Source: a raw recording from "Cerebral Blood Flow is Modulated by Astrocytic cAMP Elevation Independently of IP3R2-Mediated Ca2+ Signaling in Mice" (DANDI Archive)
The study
The authors ask whether raising cAMP in mouse cortical astrocytes changes blood vessel diameter, and whether this needs calcium release through the IP3 receptor type 2 (IP3R2). Astrocytes express bPAC, a bacterial enzyme that makes cAMP under blue light, delivered by AAV. Control mice and IP3R2 knockouts serve as comparisons.

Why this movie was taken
It is one of many similar recordings of bPAC and control mice given a 1 s blue-light pulse. Awake female, 12 weeks; somatosensory cortex from above, one-photon macroscope. The strain field names an Itpr2 mutant line, but the caption does not state this animal's IP3R2 genotype. Left: albumin-mScarlet in blood plasma (vessels bright). Right: smoothed change from the first 14 s, black -5%, mid-grey none, white +5%. Bright lines on both walls mean widening, dark lines narrowing, one of each movement. Blue light 14.2-15.2 s; its camera leak can dim all vessels. Clip 0-89.4 s, 0.6 s per frame (3 raw frames averaged), an excerpt of a longer recording. Small sideways shifts were corrected and broad brightness changes divided out; slow, even vessel brightening can come from background bleaching. No spatial scale; vessel types unlabelled.

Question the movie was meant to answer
Do surface vessels change in width after the light pulse, and if so when, where and in which direction?

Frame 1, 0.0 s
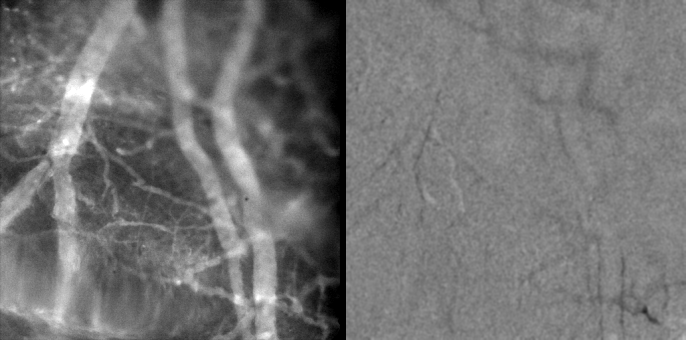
Surface vessels of the somatosensory cortex carry blood over the pia, and plasma albumin-mScarlet fills their lumens: several wide trunks run through the field, with thin, branching vessels between them. The trunks' breadth suggests that some are veins, but vessel type is not labelled. Arterial diameter is set by smooth muscle, and fluctuates with neural activity, arousal and intrinsic vasomotion in awake mice; veins have little muscle and change more passively. Astrocytes, unlabelled here, wrap vessels with endfeet and line the brain surface, and can release vasoactive signals such as prostaglandins, epoxy-fatty acids or potassium. The blue pulse at 14.2 s should make bPAC raise astrocytic cAMP, if this animal expresses it; whether any effect on diameter needs IP3R2 calcium release cannot be told from one mouse of unstated genotype.

Now the network is at unstimulated rest, close to its own 14 s average, as the mostly mid-grey change map shows. Small departures exist: fine vessels beside the left trunk have dark edges in one place and bright ones in another, more like slight displacement than a calibre change. Dark lines along the lower right vessels and a dark spot on a small branch there could mean slightly narrower lumens than average, probably ordinary awake fluctuation, or residual motion.

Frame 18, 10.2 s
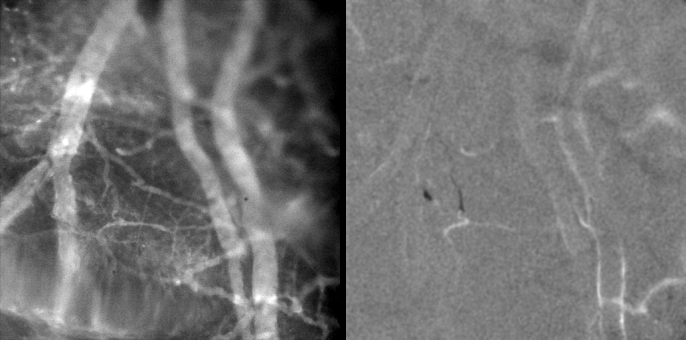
Some vessels are slightly wider than their own baseline average about 4 s before the blue pulse, so light-driven astrocytic cAMP cannot be the cause. The right-hand trunk shows this best: its lower walls were faintly dark early on, were close to average around 5 s, and now carry bright lines on both sides. A side branch at its lower end and a fine mid-field branch brighten too. At 8.4 s the upper trunk was bright on one wall and dark on the other, which means brain movement, so some of the present signal may come from motion or focus.

Spontaneous dilation is plausible: in awake mice, arousal, small body movements and vasomotion relax arteriolar muscle within seconds, but behaviour is not shown. Fine vessels near the left trunk now have dark segments, including a spot that was bright earlier, perhaps passing blood cells, uneven plasma filling or displacement. Any response after the pulse must exceed or outlast such fluctuations.

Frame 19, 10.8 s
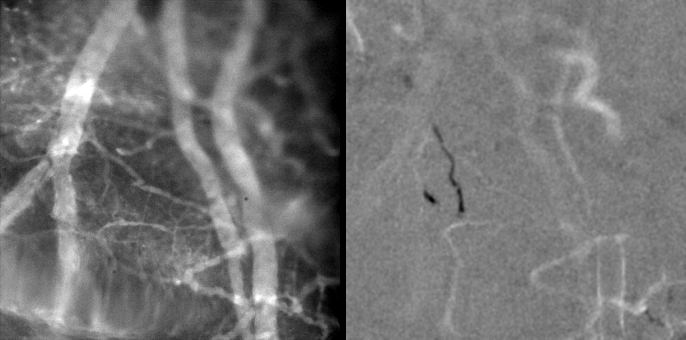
Individual small vessels seem to be changing how much plasma they hold, rather than the whole network changing its tone. Within 0.6 s, a winding branch beside the right trunk brightens along its length, while patches farther out that were bright at 10.2 s fade. A thin mid-field vessel brightens along a new downward stretch, and the dark segment near the left trunk extends up its vessel from a branch point, while a nearby dark spot persists.

These signals mostly fill whole stretches of thin lumen instead of pairing along two walls, and switch faster than arteriolar muscle usually changes diameter. Red cells exclude albumin, so shifting red-cell content or uneven flow at junctions probably explains them; a brief red- or white-cell plug could darken a segment. Slight focus change could contribute. This makes the dilation I suggested for the fine mid-field branch less likely. The right trunk's lower wall lines remain but are fainter, so its slight widening has not grown. The blue pulse is still over 3 s away.

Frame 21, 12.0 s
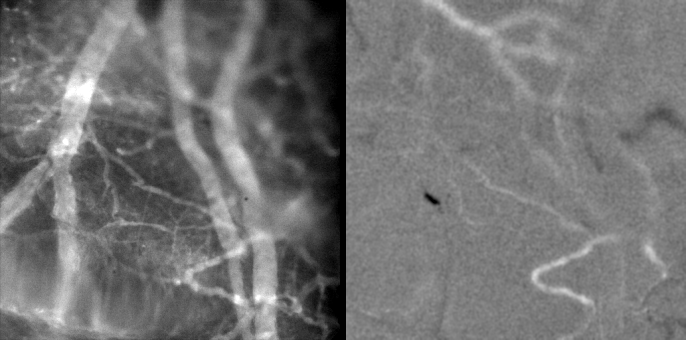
A connected set of thin vessels brightens together about 3 s before the blue light, so this network can do so with no light-driven cAMP. At 11.4 s a link branch running from the left trunk toward the middle trunk, the stretch crossing the right trunk, the V-shaped lower side branch and the blurred oblique vessel above all gain signal at once. By 12.0 s the link and the crossing fade while the V peaks; the oblique vessel stays bright. This follows the right trunk's brief widening by about 1 s, so an arousal-linked arteriolar dilation is plausible: pial arterioles in awake mice dilate within about 0.6 s of starting to run (PMC7556878). Plasma-rich blood in a shared supply would also fit.

A thin branch beside the left trunk does the opposite. Its whole length stays dark through 11.4 s, then regains plasma within one 0.6 s step, which suits a red- or white-cell plug letting go better than a narrowing. The nearby dark spot persists, so that segment remains plasma-poor. The winding branch beside the right trunk has lost its brightness and a farther stretch has darkened. The right trunk's paired wall lines have nearly vanished, so its widening was brief.

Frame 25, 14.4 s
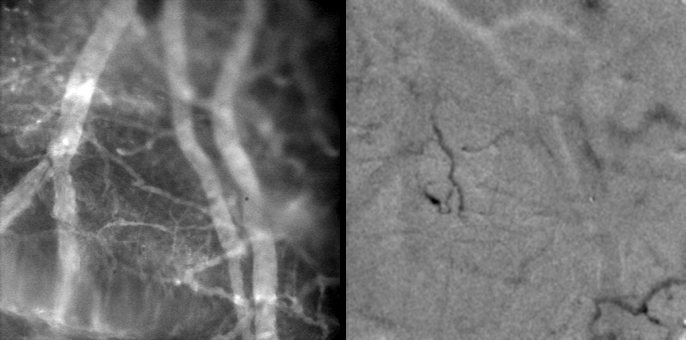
The network-wide brightening has mostly passed as the blue light comes on, while fine vessels keep losing and regaining plasma. The V-shaped lower side branch drops from bright to near baseline within 0.6 s of 12.0 s. The blurred oblique vessel behaves differently: it has stayed brighter than its average since 11.4 s, so it enters the light period already changed, by slight dilation, more plasma or focus. Any brightness it shows after the pulse therefore cannot be counted as a response by itself.

The thin branch beside the left trunk goes dark along its length again between 13.2 and 13.8 s and fades from the plasma image. That return supports intermittent red- or white-cell plugging, and because it precedes the light it cannot be a bPAC effect. The small branches beside the right trunk's lower end darken progressively from 12.6 s along their whole lumens, suggesting less plasma or some narrowing, again starting before the pulse. The trunks show no clear matched wall lines. The current frame probably catches the light's onset; cAMP would only be starting to rise, and camera leak explains the brief, faint dimming of the trunk interiors.

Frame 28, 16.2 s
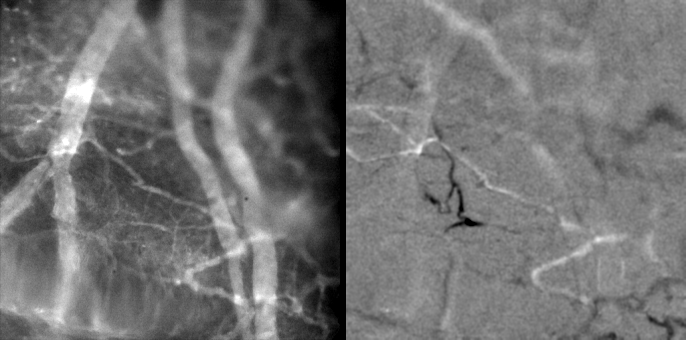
The connected thin branches brighten together again about 2 s after light onset, much as they did about 3 s before it. The branches beside the left trunk, the link from it toward the middle trunk, and the V-shaped branch beyond gain signal almost together between 15.6 and 16.2 s; only the V branch was faintly bright just beforehand. In lumens this narrow, widening could brighten the whole line, so relaxing arteriolar muscle is possible, and so is plasma-rich blood. Astrocytic cAMP could drive it, but the same pattern at 11.4 s shows that it does not need the light; arousal, or a direct effect of blue light on arteriolar muscle, seen in mice without any light-sensitive protein (PMC5290324), would also fit.

The lower right trunk carries faint bright lines on both walls at 15.6-16.2 s. It is about 2-4% wider than average, no more than its fluctuation before the pulse.

Nearby, the intermittently plugged branch refills at 15.0 s, then loses plasma again by 15.6 s; by 16.2 s the loss reaches the junction below and dims the cross-branch in the plasma image. That looks like stalled or red-cell-rich flow spreading through a junction, though local constriction is possible.

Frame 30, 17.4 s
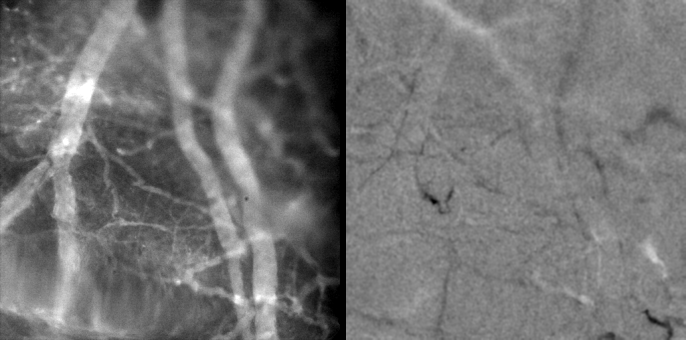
The brightening that could have been early dilation was more probably a plasma-rich stretch of blood passing through the connected branches. The branches beside the left trunk lose their extra signal by 16.8 s, while the link toward the middle trunk fades from its left-trunk end and the V-shaped branch brightens strongly along its length. By 17.4 s only the V's lower end and a short branch beyond the right trunk stay bright. That order suggests passage from the left trunk's side toward the V, and relaxed arteriolar muscle would be unlikely to recover within 0.6 s.

The plugged branch also reopens: its cross-branch refills first, leaving a dark spot at the junction, then the branch itself regains plasma by 17.4 s. This favours moving blood cells over local constriction, though the neighbouring small loop stays plasma-poor.

The right trunk's slight widening at its lower end is fading, with a faint bright line left mainly on the inner wall about 3 s after light onset. Higher up, faint dark lines along parts of its walls could mean slight narrowing or movement. No sustained diameter response is established.

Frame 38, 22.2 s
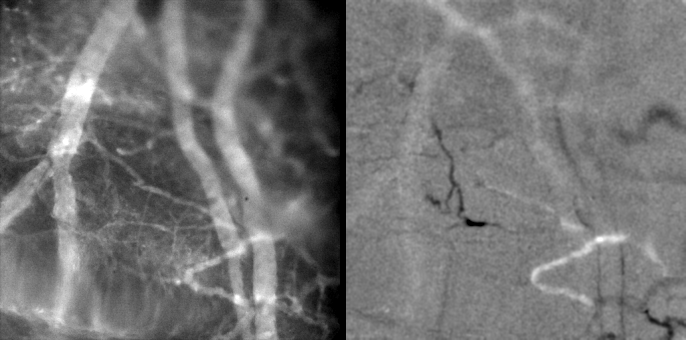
Plasma-rich blood is probably arriving in pulses in the V-shaped branch, which fills from the end where it crosses the right trunk. Its upper arm brightens by 19.8 s, the bend and lower arm are brightest at 20.4 s as this entry fades, then another pulse starts at the entry at 21.6 s and fills the V by 22.2 s. At 21.6 s the link's beginning at the left trunk is also bright, so the link may still deliver blood to the entry. The lower arm's return to near baseline between pulses favours changing red-cell content over muscle relaxation, although dilation could add to the strongest pulse.

The plug-prone branch blocks again, losing plasma down to its junction by 19.8 s. Later the loss spreads along the cross-branch toward the middle trunk while the other side refills, as if packed cells are being pushed slowly onward.

About 8 s after light onset, faint dark lines on both walls suggest slight narrowing of the lower right trunk, about 4%, no greater than its fluctuation before the pulse. The oblique vessel is still brighter than average, as it has been since 11.4 s, before the light; it has not brightened further, so this is no evidence of a light-driven dilation.

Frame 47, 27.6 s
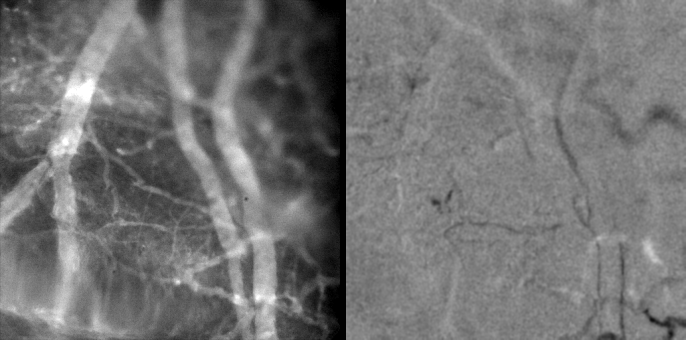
The lower right trunk has probably narrowed slightly, by about 4-5% of its width. Its paired wall lines, faint at 22.2 s, persist in every frame and are now clearer, about 13 s after light onset, while its centre has hardly moved. Such persistence argues against brief motion. Higher up, mainly the wall facing the middle trunk darkens, so displacement or focus may contribute there. Falling muscle tone would do the opposite; constriction, or passive shrinkage if this is a vein, would fit, but a cAMP cause is unproven.

The V-shaped branch drains by 24.0 s while its entry stays bright without a break until 26.4 s. A moving bolus would hardly hold still for over 4 s with the V empty beyond it, so local dilation, slow blood or the entry's position over the narrowing trunk must be considered. The V refills weakly from the entry by 26.4 s, and by 27.6 s the entry fades first. At 25.2-25.8 s the oblique vessel shows a curved path to the entry, so it may connect with the V; its fading now weakens the case for sustained dilation.

The plug-prone branch reopens by 24.0 s, but by 27.6 s the cross-branch is dark along its length, probably from red-cell-rich blood.

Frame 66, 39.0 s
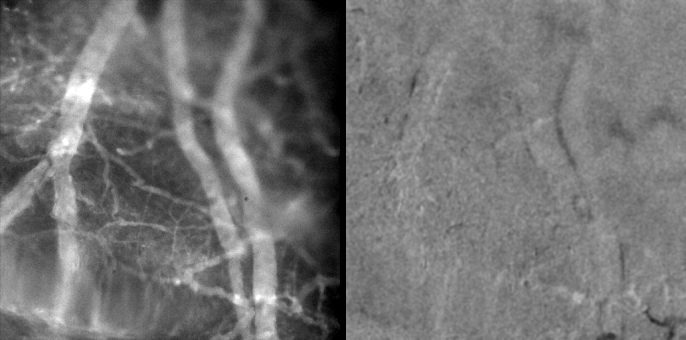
The slight narrowing of the lower right trunk lasts, then partly eases. It holds at about 5-6% through 33.6 s, with the inner line growing fainter than the outer, and falls to about 2-3% from 36 s; by 39.0 s mainly the outer wall remains dark. Higher up, the dark line stays one-sided, while the left trunk is dark on one wall and faintly bright on the other, with no change in width. That pattern indicates some tissue displacement, so the narrowing needs caution higher up. Partial recovery could reflect relaxing muscle, or a vein passively refilling.

The thin branches pulse about every 3 s. At 30.0 s the link's beginning at the left trunk, the oblique vessel and the V's entry are bright, and the V fills at 30.6 s. The entry and link lead again at 33.0 s with the V full at 33.6 s, and a weaker pulse fills it at 36.0 s. Between pulses the V returns close to baseline, so none is a sustained dilation. The oblique vessel connects with the entry, but the link brightens at the same moment, so either could supply the V. The plug-prone branch and its cross-branch largely refill by 33.6 s.

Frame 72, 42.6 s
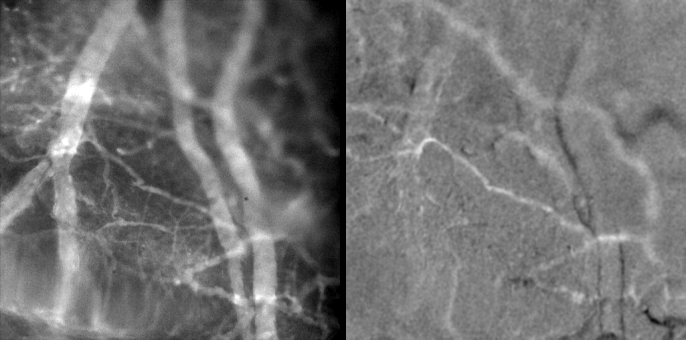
A connected set of thin vessels may now be dilating together, about 28 s after light onset. The V's entry over the right trunk brightens first, at 40.2 s, and stays bright; the curved part of the oblique vessel follows, then its upstream stretch by 41.4-42.0 s. A single plasma bolus would reach the feeder first, so this order weakens my passing-bolus explanation, although separate boluses are possible. The link branch brightens from its left-trunk end at 42.0 s and along its whole length by 42.6 s, with fine branches beside both trunks.

Relaxing arteriolar muscle could explain such spread, since dilation is known to conduct upstream along arterioles. But a similar brightening at 16.2 s faded within 1.2 s, so persistence must decide; spontaneous arousal could also cause it.

The lower right trunk again has dark lines on both walls, so its slight narrowing has returned. If it is a vein, this may be passive. The V's bend darkens locally, so its plasma content is still uneven.

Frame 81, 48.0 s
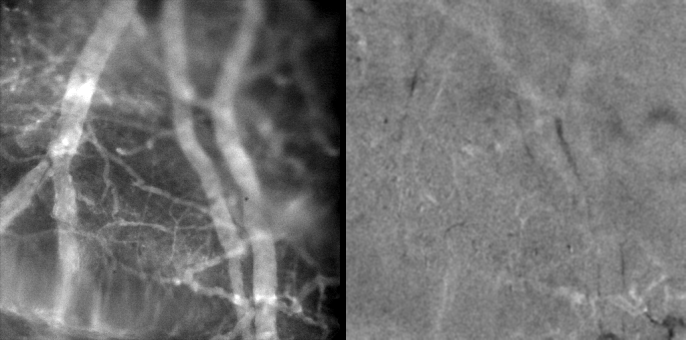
The connected thin vessels have not dilated in any lasting way; they are passing plasma-rich blood again. The link branch loses most of its extra signal within 0.6 s of 42.6 s, just as the V fills along its whole length. Both are near baseline by 44.4 s, brighten together at 45.6 s, then fade, and are almost gone by 48.0 s. This weakens the conducted dilation I suggested at 42.6 s: muscle would hardly relax and recover that fast, whereas changing red-cell content entering a shared supply could.

The oblique feeder's upper stretch stays bright through 46.8 s, so slight transient dilation there remains possible, but it too fades by 48.0 s. A short branch beyond the V's entry holds plasma-rich blood from 45.6 to 46.8 s, probably flowing slowly.

The lower right trunk stays slightly narrowed, with dark lines on both walls through 46.8 s that weaken by 48.0 s, about 34 s after light onset. This waxing and waning could be venous shrinkage, fluctuating tone or residual displacement, and cannot be assigned to cAMP.

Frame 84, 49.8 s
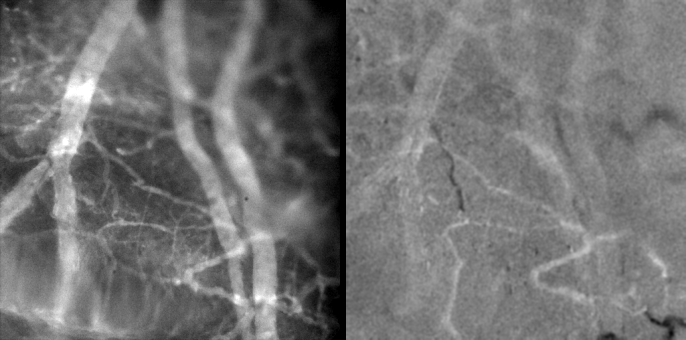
The right trunk widens by about 3-4% for about a second, about 34 s after light onset, so its narrowing was not a steady state. Dark lines flip to bright on both lower walls at 48.6-49.2 s; higher up, the outer wall brightens while the inner wall's dark line lifts. By 49.8 s the lower lines have gone and the inner wall is darkening again. Brief venous distension, perhaps from body movement, or a focus shift would fit better than astrocytic cAMP.

About a second later the fine vessels brighten together, the same sequence as at 10.2-11.4 s before the light, so a movement or arousal event may drive both. Plasma-rich blood runs along the cross-branch toward its bend by 49.2 s and down the next branch by 49.8 s, away from the middle trunk and opposite to the push I proposed at 22.2 s, so flow there may reverse. The plug-prone branch loses plasma in 0.6 s as the link and V brighten together.

A side branch brightens first, then a streak lengthens down the middle trunk, possibly a stream of draining plasma; if so, that trunk is probably a vein.

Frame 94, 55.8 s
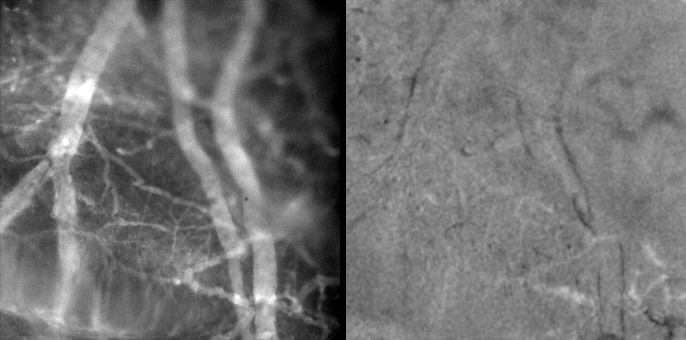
The link branch and the V-shaped branch receive plasma-rich blood at different moments, so neither is holding a dilation. The 49.8 s surge has largely gone by 51.0 s, and the plug-prone branch refills. At 51.6 s a fresh bolus lights a path from beyond the left trunk, across it and into the link, while the V shows extra plasma only at its feeder and entry. By 52.8 s the link is near baseline and the whole V is full; by 54.0 s the V has drained. The link therefore probably has a supply crossing the left trunk rather than arising from it, as pial arterioles often cross veins.

The lower right trunk is slightly narrowed again, with dark lines on both walls from 51.6 s to now, about 41 s after light onset. Higher up, all three trunks darken mainly on the same side, and a small hooked vessel has dark and bright edges, so tissue displacement contributes. Slow venous shrinkage remains possible, but a cAMP effect is unproven. The cross-branch darkens by 54.0 s, then partly recovers, consistent with passing red cells or displacement.

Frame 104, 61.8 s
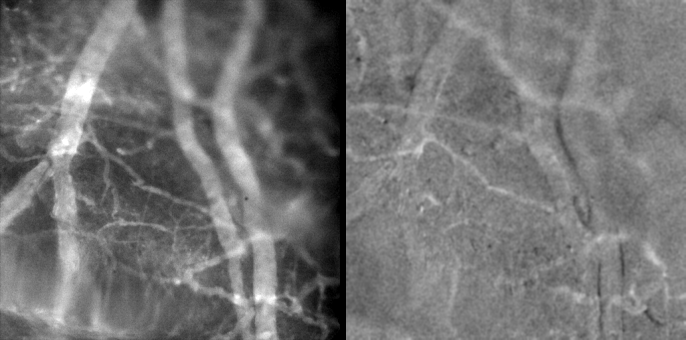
Plasma-rich blood enters the thin branches in repeated pulses, and the oblique feeder now keeps some extra signal between them. The V's entry peaks at 57.0 s and its bend and lower arm stay bright at 57.6 s as the entry fades; after partial draining, the same entry-first order repeats at 60.0-60.6 s. At 60.0 s the feeder lights continuously into the entry, strengthening its role as the V's supply.

By 61.8 s the V is draining, yet a new pulse crosses the left trunk into the link, and a second thin vessel crosses that trunk toward the middle one. The feeder's upper stretch remains bright from 57.0 s and strengthens by 60.0 s, so slight dilation beneath the pulses is possible, but its lower course fades, and arousal could explain it as well as cAMP.

The lower right trunk stays slightly narrowed, with paired dark lines about 47 s after light onset. The left and middle trunks brighten diffusely inside, perhaps collecting plasma-rich blood, though background change is possible.

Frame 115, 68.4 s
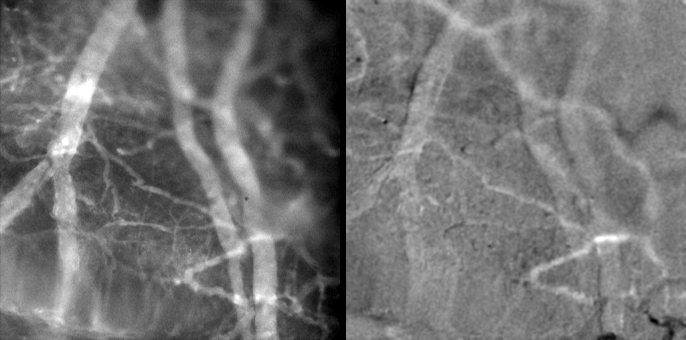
The thin branches are still being filled and emptied, and the oblique vessel is not holding a dilation. The whole V and its entry are bright at 63.0 s as the link fades, yet V and link are close to baseline at 64.2 s and the oblique vessel by 64.8 s, which overturns the slight sustained dilation I allowed at 61.8 s. At 65.4 s the link and V light together with the route below the cross-branch, just as the plug-prone branch goes dark along its whole length; it regains plasma over the next 1.2 s. This is the 49.8 s pattern again, so plasma-rich blood may be steered past that branch at its junction. The link joins the V's upper arm and may partly supply it, as pial arterioles often interconnect. The next pulse shows in the oblique vessel and weakly in the link at 67.2 s, is strong in the link and entry at 67.8 s and fills the V by 68.4 s.

The lower right trunk's slight narrowing eases: its paired dark lines fade from 64.2 s and are nearly gone by 67.2 s, about 53 s after light onset, as its lumen brightens diffusely. Passive venous refilling would fit, though displacement or focus could contribute; a cAMP effect remains unproven.

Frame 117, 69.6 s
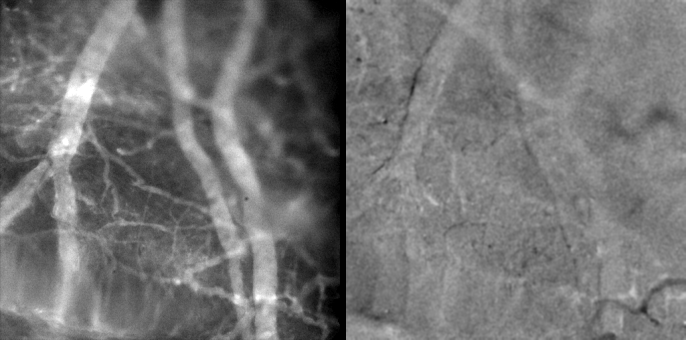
The thin branches empty of the plasma-rich bolus within about 1.2 s, again from the entry onward. By 69.0 s the V's entry is back near baseline and its upper arm is nearly so, while the lower arm stays bright. The short branch beyond the entry still holds extra plasma at its lower end, so the bolus probably divides there. The link fades too, and by 69.6 s only the feeder's upper stretch keeps a weak signal. Loss this fast argues against muscle-driven dilation.

The winding branch beside the lower right trunk does the opposite: dark patches join into a continuous dark line, suggesting that red-cell-rich or slowed blood is filling it. Local narrowing or displacement remains possible.

The lower right trunk shows no clear paired lines, so its narrowing has not returned about 55 s after light onset. The left and middle trunks darken mainly along one matching side, which fits tissue displacement better than a calibre change.

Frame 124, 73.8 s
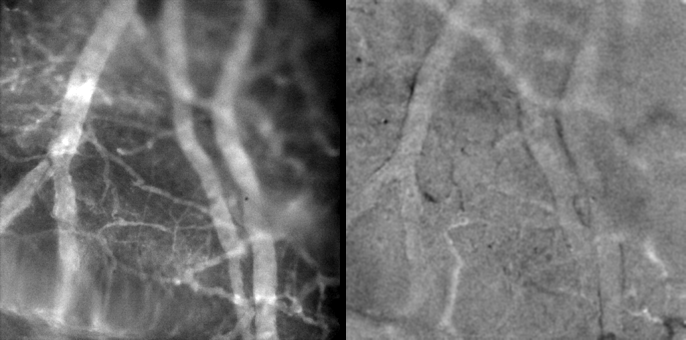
Red-cell-rich and plasma-rich blood keeps passing through the thin branches. The winding branch beside the lower right trunk stays dark through 70.8 s, then largely refills by 72.6 s, so moving or briefly stalled cells fit better than constriction. A weak bolus fills the link and V at 72.0-72.6 s and is mostly gone by 73.8 s, while the short branch beyond the V's entry stays bright.

The small segment of the loop beside the plug-prone branch, plasma-filled for the last 40 s, loses its plasma between 72.6 and 73.8 s, the same spot that darkened before the light. A cell or packed cells lodging again at a favoured narrow site would explain this. Plasma also repeats its 49 s route: the cross-branch is bright, then the branch below its bend fills by 73.8 s, just as the plug-prone branch darkens faintly. Blocking one path may redirect flow into the other.

The feeder's upper stretch dims at 70.8 s, then brightens steadily to 73.8 s even as the V drains; a new bolus or slight dilation could explain this. The lower right trunk's dark lines are only faintly visible again, within its ordinary fluctuation. Higher up, darkening mainly on matching sides of all three trunks indicates displacement, so a cAMP effect remains unproven.

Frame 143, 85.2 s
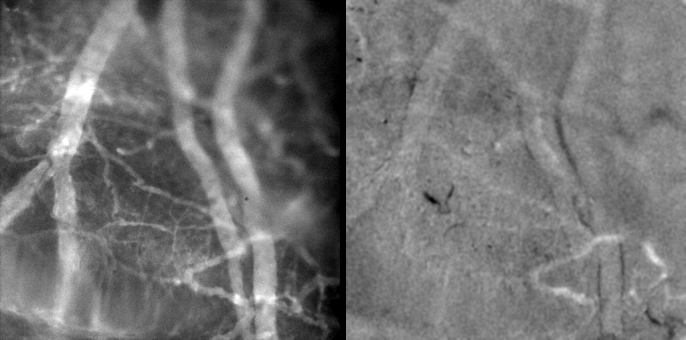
Plasma-rich boluses and red-cell plugs still dominate the thin branches, while the lower right trunk narrows again with lapses. At 76.2 s the plug-prone branch, its junction and the small loop go dark together in one 0.6 s step, as the branch below the cross-branch's bend fills; the V follows at 76.8 s. The branch reopens within about 1.2 s, but the loop stays plasma-poor. The link leads at 78.6 s and the V's entry and the whole V are bright at 79.2 s. At 81.6 s a bolus crosses the left trunk and fills the whole link to the entry, and the V fills 0.6 s later. This strengthens the case that the link joins the V's supply at the entry. All are dim by 83.4 s; the V and short branch refill by 85.2 s without the link, so they have another supply, or the bolus has already passed.

The plug-prone branch loses plasma again at 81.6 s as the cross-branch route fills, consistent with redirected flow; it then clears except near the junction, where cells probably linger.

The lower right trunk's paired dark lines weaken at 75.6-76.2 s, return at about 3-6% narrowing, lapse at 79.8-80.4 s, about 1 s before the 81.6 s pulse, then return. Such waxing and waning still cannot be assigned to cAMP.

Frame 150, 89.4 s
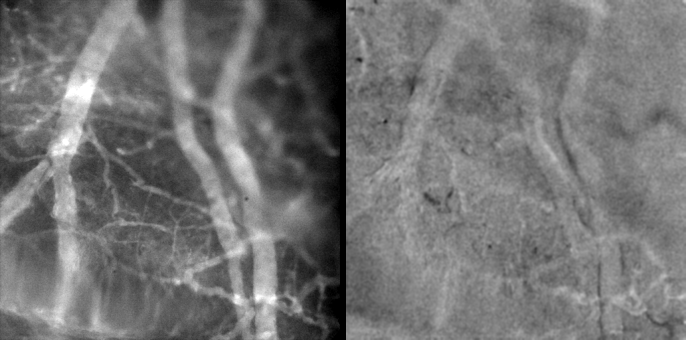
Plasma-rich blood again passes through the thin branches without leaving them dilated, so the clip ends with no lasting dilation after the light pulse. The V and its entry drain within 0.6 s of 85.2 s, lower arm last. By 88.2 s a new bolus fills the link, the entry, the V and the short branch beyond. The link fades first by 88.8 s, and nearly all are dim by 89.4 s. This supports the second explanation I gave at 85.2 s: the bolus had probably already left the link.

The lower right trunk's slight narrowing lapses at 86.4-87.0 s, with faint brightening along its walls and the outer wall brightening higher up, then paired dark lines return by 88.2 s at about 4%, about 74 s after light onset. As at 48.6 s, the lapse comes a second or so before a pulse in the thin branches, so brief venous distension or a movement-related focus shift, with arousal behind both, could explain the pair. The cross-branch brightens in the same moment. The cells in the plug-prone branch's loop gradually disperse but have not fully cleared. Slight trunk narrowing recurs but is intermittent, and nothing here ties it to cAMP.

